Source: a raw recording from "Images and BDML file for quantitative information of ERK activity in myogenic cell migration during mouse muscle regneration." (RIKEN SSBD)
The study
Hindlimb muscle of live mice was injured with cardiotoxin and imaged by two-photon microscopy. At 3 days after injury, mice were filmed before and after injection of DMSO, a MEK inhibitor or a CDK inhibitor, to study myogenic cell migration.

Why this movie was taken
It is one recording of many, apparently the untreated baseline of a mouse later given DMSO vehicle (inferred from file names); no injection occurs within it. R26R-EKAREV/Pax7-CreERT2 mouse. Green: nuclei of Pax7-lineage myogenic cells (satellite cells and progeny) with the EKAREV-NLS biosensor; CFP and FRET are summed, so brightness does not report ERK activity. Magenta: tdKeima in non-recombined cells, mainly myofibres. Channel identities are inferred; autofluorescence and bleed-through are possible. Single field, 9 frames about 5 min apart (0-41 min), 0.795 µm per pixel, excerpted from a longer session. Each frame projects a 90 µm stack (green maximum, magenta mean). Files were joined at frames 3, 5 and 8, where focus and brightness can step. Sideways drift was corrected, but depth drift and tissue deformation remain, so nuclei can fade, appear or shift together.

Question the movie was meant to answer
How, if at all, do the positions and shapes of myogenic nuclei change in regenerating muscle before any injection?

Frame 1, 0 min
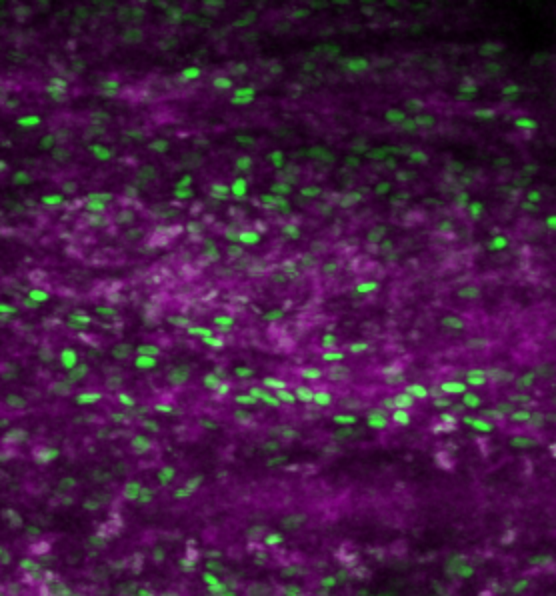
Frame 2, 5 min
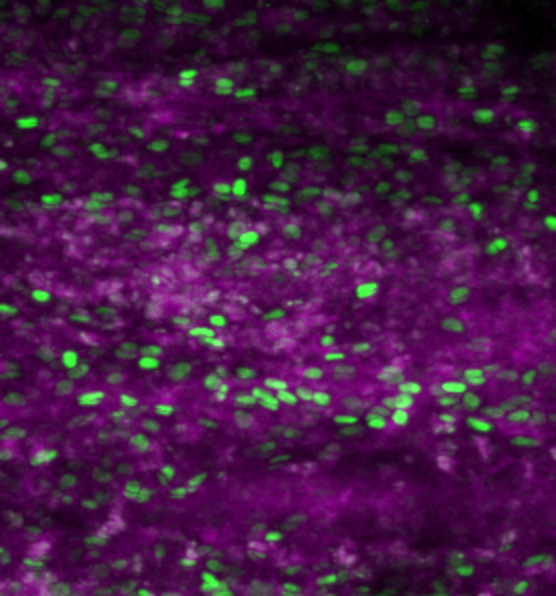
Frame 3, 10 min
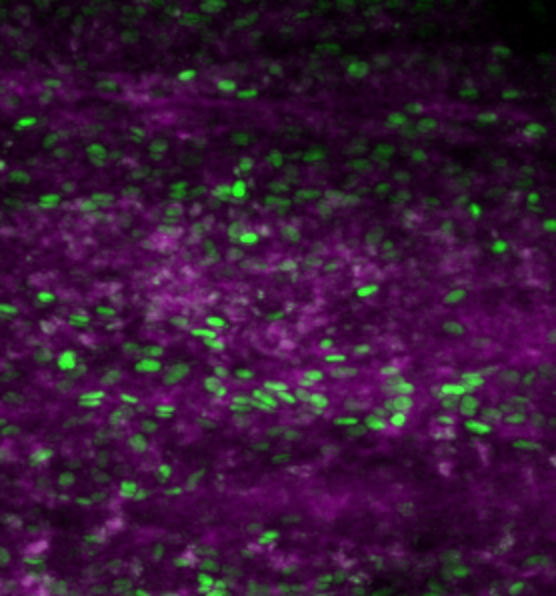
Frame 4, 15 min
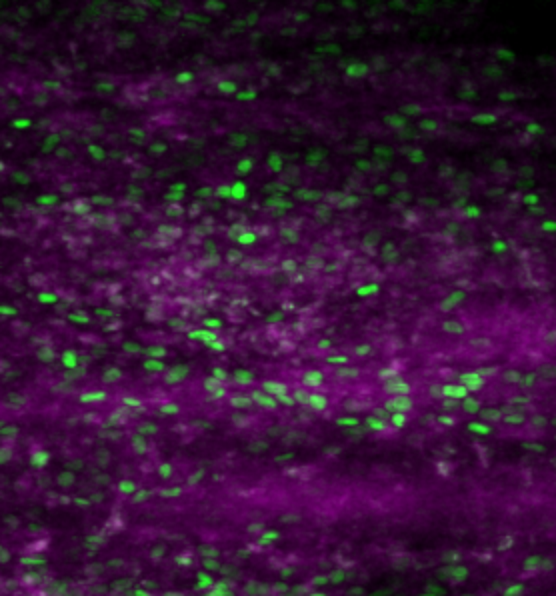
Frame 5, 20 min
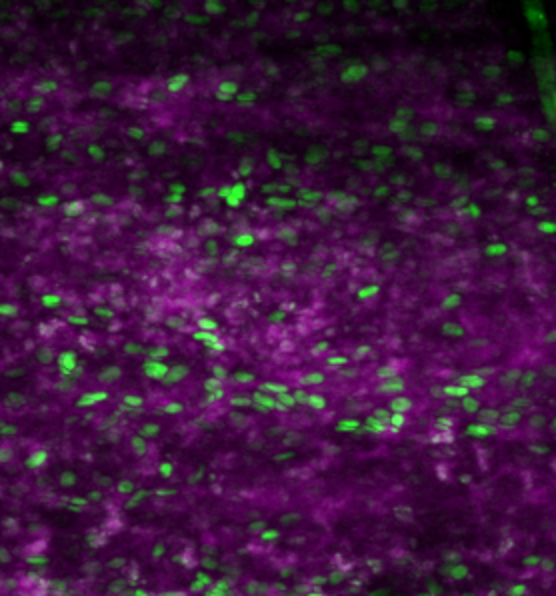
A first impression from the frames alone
The longest traveller crosses the fibre axis obliquely and stays tilted. Seen: the nucleus tilts by 5 min, moves about 35 µm in a consistently oblique direction, with larger and smaller steps, and ends dimmer and rounder. Neighbours including the bright elongated nucleus to its left stay. Inference: the cell may be leaving one sleeve for another through a breach, following a vessel or endomysial surface, or moving deeper. Elsewhere, migration along ghost fibres is mainly longitudinal, so a sustained oblique path is unusual enough to follow. Brightness cannot indicate ERK activity here.

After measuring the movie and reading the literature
One muscle-forming nucleus drifts slantwise through injured muscle
In living mouse muscle three days after injury, one muscle-forming nucleus moved about 31-35 micrometres in 41 minutes, first along the fibres and then on a slant with its body tilted along its route, but the flattened movie cannot show whether it changed fibre sleeve.

What cannot be tested comes first. The claim that a cell crosses from one fibre sleeve to another needs its depth and a matrix marker; the projected excerpt has neither. The one guide test possible, whether the path follows an edge of the smooth tdKeima fibre, did not beat random placement.

What is seen is one nucleus. Three days after cardiotoxin, the median drift-corrected net movement of 110 fully tracked nuclei over 41 minutes is 5.5 µm. The nucleus right of centre is isolated and visible in 9 of 9 frames. It moves 34.9 µm raw and 31-35 µm relative to tissue or to any of six neighbours. It ties for the longest track with an almost axial one (30.7 versus 30.5 µm).

The slant is real but smaller than it looks. The tissue slides downward, and the slope falls from 36° to 27-31° by regional drift and to 16-35° by single neighbours; the closest neighbour gives the least, 16° and 10 µm across. The fibre axis is within 2° of horizontal. The first and largest step is nearly axial (10°), so the path bends rather than being oblique throughout. The nucleus tilts in 8 of 8 later frames, within 8° of its net path. That alignment is typical of moving nuclei here: median mismatch 9°, against 30° in nearly still ones. Dimming and rounding are clear only in the last frame.

Several measurements weaken the finding. Three of 17 straight movers in this field run over 20° off axis, so it is not unique; one is a second slanted nucleus creeping along its slant. Sustained tilt is common in nuclei that go nowhere: 28 of 31. In other movies, of four candidates inspected only one is acceptable, and its neighbour partly co-moves. No frequency is claimed.

Projection cannot make a lone nucleus travel 31 µm, but depth movement, tissue shear and smear within the stack could alter slope and final shape. Averaging applies to the magenta and may hide a boundary; excerpting hides earlier and later path.

The likeliest account, inferred, is ordinary migration along a locally slanted surface. A cross-axis shift of 10-19 µm is no more than about one fibre's width, so it could stay in one sleeve. The source paper was not found, the record has no text, and the ghost-fibre paper was not open. The nearest opened result is zebrafish muscle stem cells leaving a boundary toward injury. What remains new is one measured mouse track.

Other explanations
(a) Sleeve-to-sleeve crossing through a breach, about 8%. For: 10-19 µm across the axis. Against: no more than about one fibre's width (established knowledge), so no crossing is required; no laminin. 
(b) Movement across the width of one sleeve or fibre surface without a slanted guide, about 18%. Same evidence; cannot be separated. 
(c) Depth movement as main source of the slope and final dimming, about 10%. For: last frame dim and round; maximum projection hides depth. Against: one frame only; field brightness varies between frames. 
(d) Tissue drift, or shear between depths, as main source of the slope, about 3%; of the whole movement, about 0. For: the closest neighbour cuts the slope to 16°. Against: the slope stays above 15° with 6 of 6 neighbours, and no neighbour moves left by more than 1 px against 35 px for the target. 
(e) Identity swap, about 1%: isolated, one object in 9 of 9 frames.

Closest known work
Nearest opened: PMC10508982 (passages): live zebrafish muscle stem cells move along the myoseptum, then detach into the myotome towards injury. Same: follows one boundary, then changes direction. Differs: fish, focal injury, no comparison with the fibre axis in passages read. 
PMC7721365 (review, passages): activated myogenic cells emerge above the basal lamina and migrate toward injury; in vivo mechanism little studied. Same: movement outside the niche is expected. Differs: no oblique track in passages read. 
PMC4744135 (Webster 2016, mouse intravital, ghost fibres): tried, not open; title known from citations, its longitudinal migration result only from memory, so a lead, not a test. 
Left as new: one measured slanted mouse track; no new principle.

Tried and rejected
Drift as cause of the movement: rejected. 
Path along the smooth tdKeima edge: suggested by some contours, failed against random placements; no positive control, so not proof of absence. 
Uniqueness: rejected, 3 of 17 straight movers here are over 20° off axis; one of the three is a rounder nucleus moving up, path 74° from its tilt. 
'Oblique travellers are a reproducible class': not supported; 4 candidates in other movies inspected, 1 accepted with a reservation. 
Tilt predicts oblique travel: rejected, 28 of 31 sustained tilted nuclei moved 12 µm or less or failed to be followed further. 
Own error: mirrored nuclear angles in checks, corrected in a check.

